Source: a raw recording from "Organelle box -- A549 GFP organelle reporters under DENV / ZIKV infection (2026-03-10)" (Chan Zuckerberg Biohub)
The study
Live A549 human lung adenocarcinoma cells, each well carrying one GFP-tagged organelle marker, were imaged in 3D every 6 h on a spinning-disk confocal in two uninfected wells, one Dengue-virus well and one Zika-virus well per marker. The collection allows organelles and cell shape to be compared with and without infection.

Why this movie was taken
It is one field of an uninfected control (well A2), one of 31 control fields with this marker; it was not chosen for what it shows. Left: GFP-tagged H2BC21, a chromatin marker, as the archive's maximum projection, which may not span the cells' whole depth; gamma 0.7, and the brightest parts can saturate. Right: label-free phase of the same field, one plane, reconstructed from brightfield. 0.353 µm per pixel. Only 4 frames, at 0, 6, 12 and 18 h after the first; cells can move, divide or detach unseen between them. No virus was added here; in infected wells filming began a few hours after virus addition. Bleaching, drift and focus are not corrected. Fields of one well may overlap and are not independent replicates.

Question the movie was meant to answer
Without virus, what do the nuclei, their chromatin signal and the cells' number, shape and arrangement do over 18 h, if anything, as a baseline for the infected wells?

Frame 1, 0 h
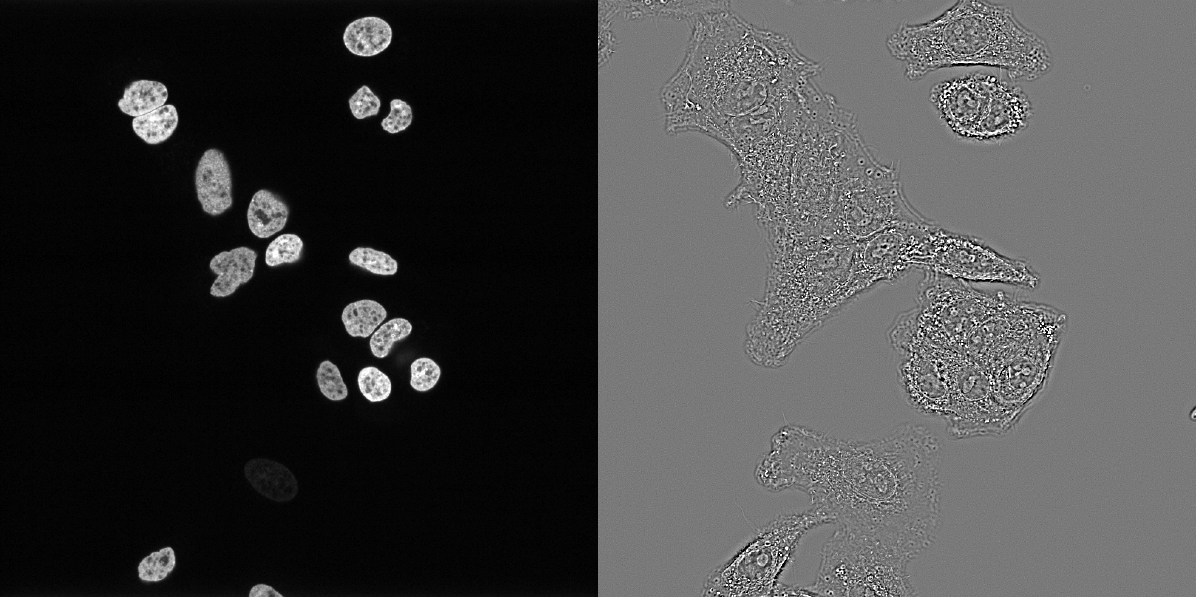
These A549 cells, an epithelial line from human lung adenocarcinoma, carry GFP on H2BC21, a core histone H2B that is built into nucleosomes, so the signal maps where chromatin lies and how densely it is packed. H2B synthesis normally rises in S phase, and chromatin condenses at mitosis before being shared between daughters. Dengue and Zika copy their RNA in the cytoplasm on ER membranes, but flavivirus capsid protein also enters the nucleus (PMC11326614), and dengue capsid binds core histones including H2B in liver cells (PMC3164731), so nuclear changes in infected wells could be direct or indirect. This uninfected field shows what growth, migration and 18 h of imaging do by themselves.

The population is in interphase: about 18 nuclei, one cut by the field edge, have mostly smooth outlines and finely textured chromatin, and none shows condensed chromosomes. The dark holes are chromatin-poor regions, the larger ones probably nucleoli. Nuclei vary in size and shape, one deeply lobed, as is common in aneuploid cancer lines. One nucleus is far dimmer than the rest, probably from low expression of the tagged histone.

The cells are subconfluent, spread in cohesive islands with open substrate around them. One compact, granular body holds two small nuclei, matched in area (about 130 µm²) and H2BC21 signal, either recent daughters still together or a binucleate cell; later frames may tell.

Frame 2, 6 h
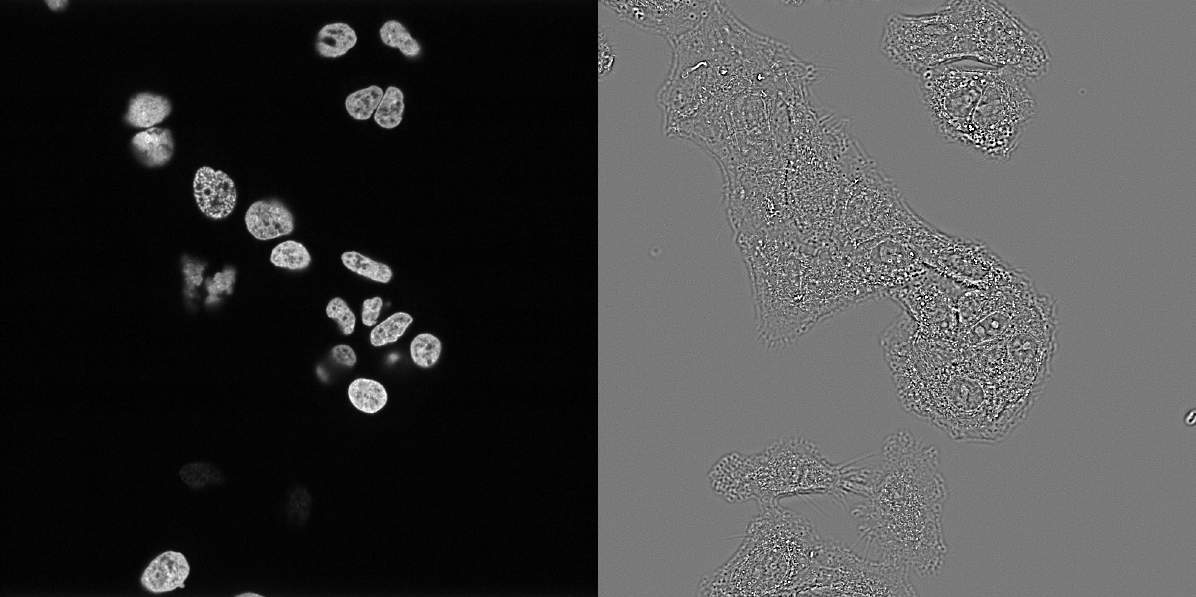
The population is proliferating: visible nuclei rise from 18 to about 24, one of them entering at the field edge, so three to five divisions were probably completed unseen. The dimmest nucleus is replaced by two similarly dim ones in separate cells joined by thin processes; together they carry about nine-tenths of its H2BC21 signal, as expected if sisters share inherited nucleosomes. The single nucleus in the upper cell has become two, each with about half its signal, with no clear boundary between them, so cytokinesis may be incomplete. In the crowded island a pair likewise flanks the place of one former nucleus; its faint bodies could be out-of-focus nuclei or fragments.

One nucleus in the large island has swapped fine chromatin for coarse bright clumps around persistent dark holes, which suggests early prophase condensation. The lobed nucleus is now two masses side by side in a flat cell sheet. Their ragged look partly reflects defocus, so they could be respread daughters, or one nucleus pulled into two lobes. The nucleus near the bottom edge has grown from about 166 to 240 µm² and its signal has nearly doubled, consistent with histone accumulation through S phase.

The crowded island has closed the narrow gap to the large one. The compact cell has spread toward its neighbour and its paired nuclei are somewhat larger, fitting post-mitotic recovery, but they remain pressed together, so binucleation is still possible.

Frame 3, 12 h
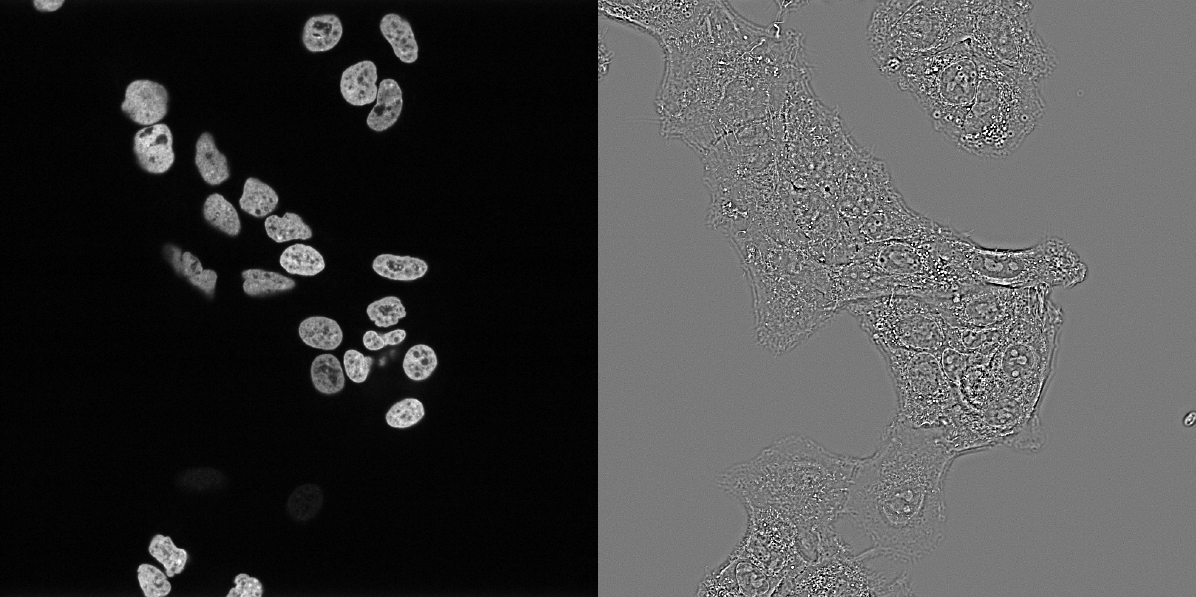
The population keeps dividing, and visible nuclei rise from about 24 to 27. The clumped nucleus has been replaced by two smaller, finely textured nuclei of similar H2BC21 intensity, flanking its former place. This supports the prophase reading, with chromosome segregation and decondensation completed unseen. Its neighbour has also given way to two smaller nuclei of near-equal signal on either side of its old position, so a second division there is likely. The bottom-edge nucleus has become a close pair, probably sisters, though one could have entered from outside. No nucleus shows mitotic condensation now.

Where the two ragged masses lay there are now two irregular nuclei about 27 µm apart, one deeply lobed. Together they match the signal of the lobed nucleus at 0 h, which favours division over simple deformation, although their identity is not certain.

In the crowded region, two of the faint bodies are apparently replaced by full, sharply outlined nuclei, favouring out-of-focus nuclei, perhaps in rounded daughters that have since flattened. Tiny chromatin bodies lie beside a dumbbell-shaped nucleus, suggesting micronuclei or fragments from faulty segregation.

The formerly compact cell's nuclei have grown to about 205 µm² each and are now offset, making separate daughters likelier, though binucleation is not excluded. Cells also spread: a dim-nucleus cell now reaches the large island, and one island-edge cell extends a broad protrusion onto open substrate.

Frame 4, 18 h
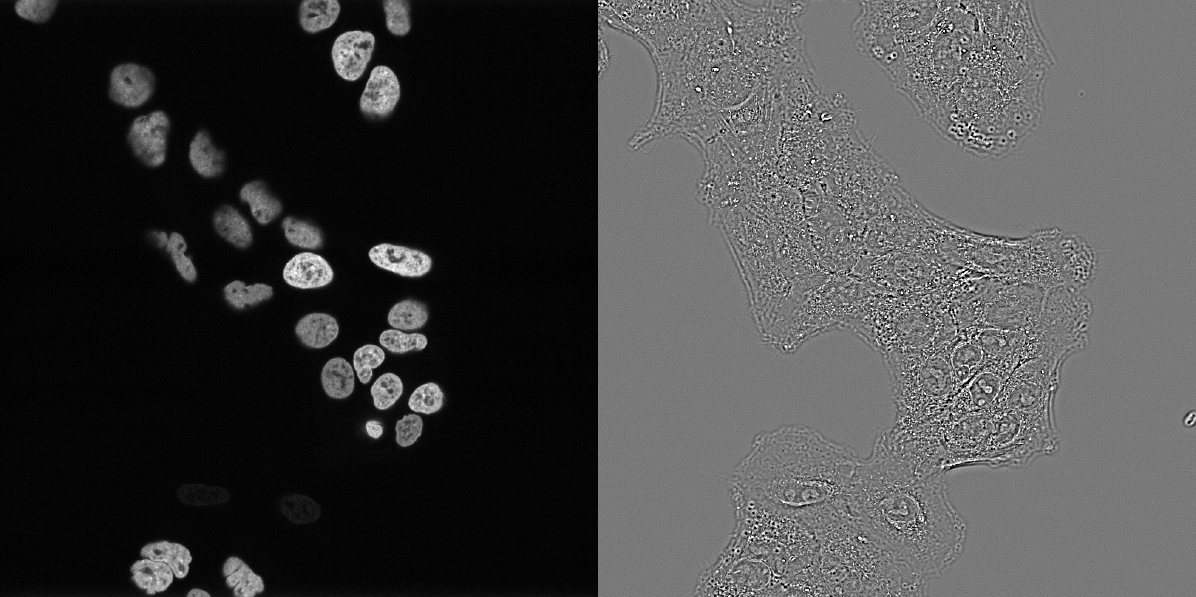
The population is now dominated by growth, migration and packing: no nucleus shows clear mitotic condensation, and full nuclei rise only from about 27 to 29. One appears at the bottom edge and could have moved in. The other joins the crowded cluster, where an unseen division or a nucleus entering the imaged depth would both fit.

Two central nuclei enlarge by about a third and their H2BC21 signal rises by roughly 40 to 70%. The formerly compact cell's two nuclei reach about 265 µm², twice their area at 0 h, and their signal has about doubled too. Both changes fit growth and histone accumulation through S phase, though flattening, expression or focus could contribute. Upper-island nuclei look smoother and about half as bright, probably from defocus rather than chromatin remodelling.

Nuclear abnormalities persist. The dumbbell nucleus probably becomes the elongated one with a thick constriction, favouring deformation over division. A neighbour carries a bud, and a compact body about 6 µm across, brighter than its neighbours, lies nearby: a condensed fragment, a large micronucleus, or a nucleus only partly inside the imaged depth. A nucleus at the bottom edge is cut by deep clefts, and the deeply lobed nucleus still has a faint satellite lobe.

Nuclei in the separate island shift together by roughly 4 to 10 µm away from its free edge, while that edge stays put, suggesting coordinated movement within spread cells. The crowded cells broaden outward, and cells now cover about half the field, up from about 38% at 0 h.

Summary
A549 cells grow as cohesive epithelial islands. They copy their chromatin, condense and share it at mitosis, then respread. H2BC21 stays in nucleosomes, so daughters inherit the chromatin and, usually, similar label levels.

At 0 h, about 18 interphase nuclei lay in separate islands. By 6 h there were about 24: the dimmest nucleus had become two similarly dim ones in cells still joined by thin processes, the upper cell had gained a second nucleus, each with about half the original signal, and the crowded island had met the large one. One nucleus showed prophase-like clumping. At 12 h two smaller, finely textured nuclei stood in its place, its neighbour had probably divided too, and the count reached about 27. A dim daughter had spread to meet the large island. By 18 h about 29 nuclei were visible, and two central ones were larger and brighter. The small paired nuclei of the compact cell at 0 h had doubled in area and signal, consistent with passage through S phase.

Some of the increase reflects nuclei entering the field or imaged depth. Lobed, constricted and budded nuclei persisted among otherwise healthy-looking, spread cells.

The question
Partly answered. Without virus, the visible nuclei rise from about 18 to 29, mostly through division that was never caught in the act, plus some entry. Cell cover rises from about 38% to 49% of the field. Three other uninfected fields gave a similar trend (roughly 26–28 to 38–43 nuclei by automated count), with mitotic figures among them. Most nuclei keep finely textured chromatin with dark, probably nucleolar, holes; clumping appears in one nucleus at 6 h and is gone at 12 h. Cells stay attached, spread and join islands, with no widespread rounding or loss. Lobed nuclei, small chromatin bodies and variable brightness also occur, so these alone should not be credited to infection. The smooth, dim look of many nuclei at 18 h is probably defocus. Six-hour gaps hide mitoses and possible deaths, and one field cannot give a population rate or establish a difference from infected wells.

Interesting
1. Low H2BC21 signal seems heritable: the dimmest nucleus at 0 h gives two similarly dim ones that stay dim to 18 h, their combined signal remaining near the parent's. This could mean a stable low-expression state or reporter silencing. Sister identity is likely, the mechanism unknown. Test by sorting and cloning dim cells, then measuring tagged and total H2B.

2. The crowded cluster holds tiny chromatin bodies and a dumbbell nucleus at 12 h, and a budded nucleus and a bright 6 µm body at 18 h. Faulty segregation could produce these, but deformation by neighbours, a dying fragment or a nucleus partly outside the imaged depth could too. Confidence is moderate that the shapes are abnormal, low for cause. Test with imaging every few minutes, plus lamin, centromere and caspase markers.

3. In the separate island, nuclei move roughly 4 to 10 µm away from the free edge between 12 and 18 h while that edge stays put; other nuclei move differently, arguing against simple drift. Cytoskeletal forces may be repositioning nuclei. Confidence is moderate in the movement, low in mechanism. Test with actin and microtubule imaging and LINC-complex disruption.

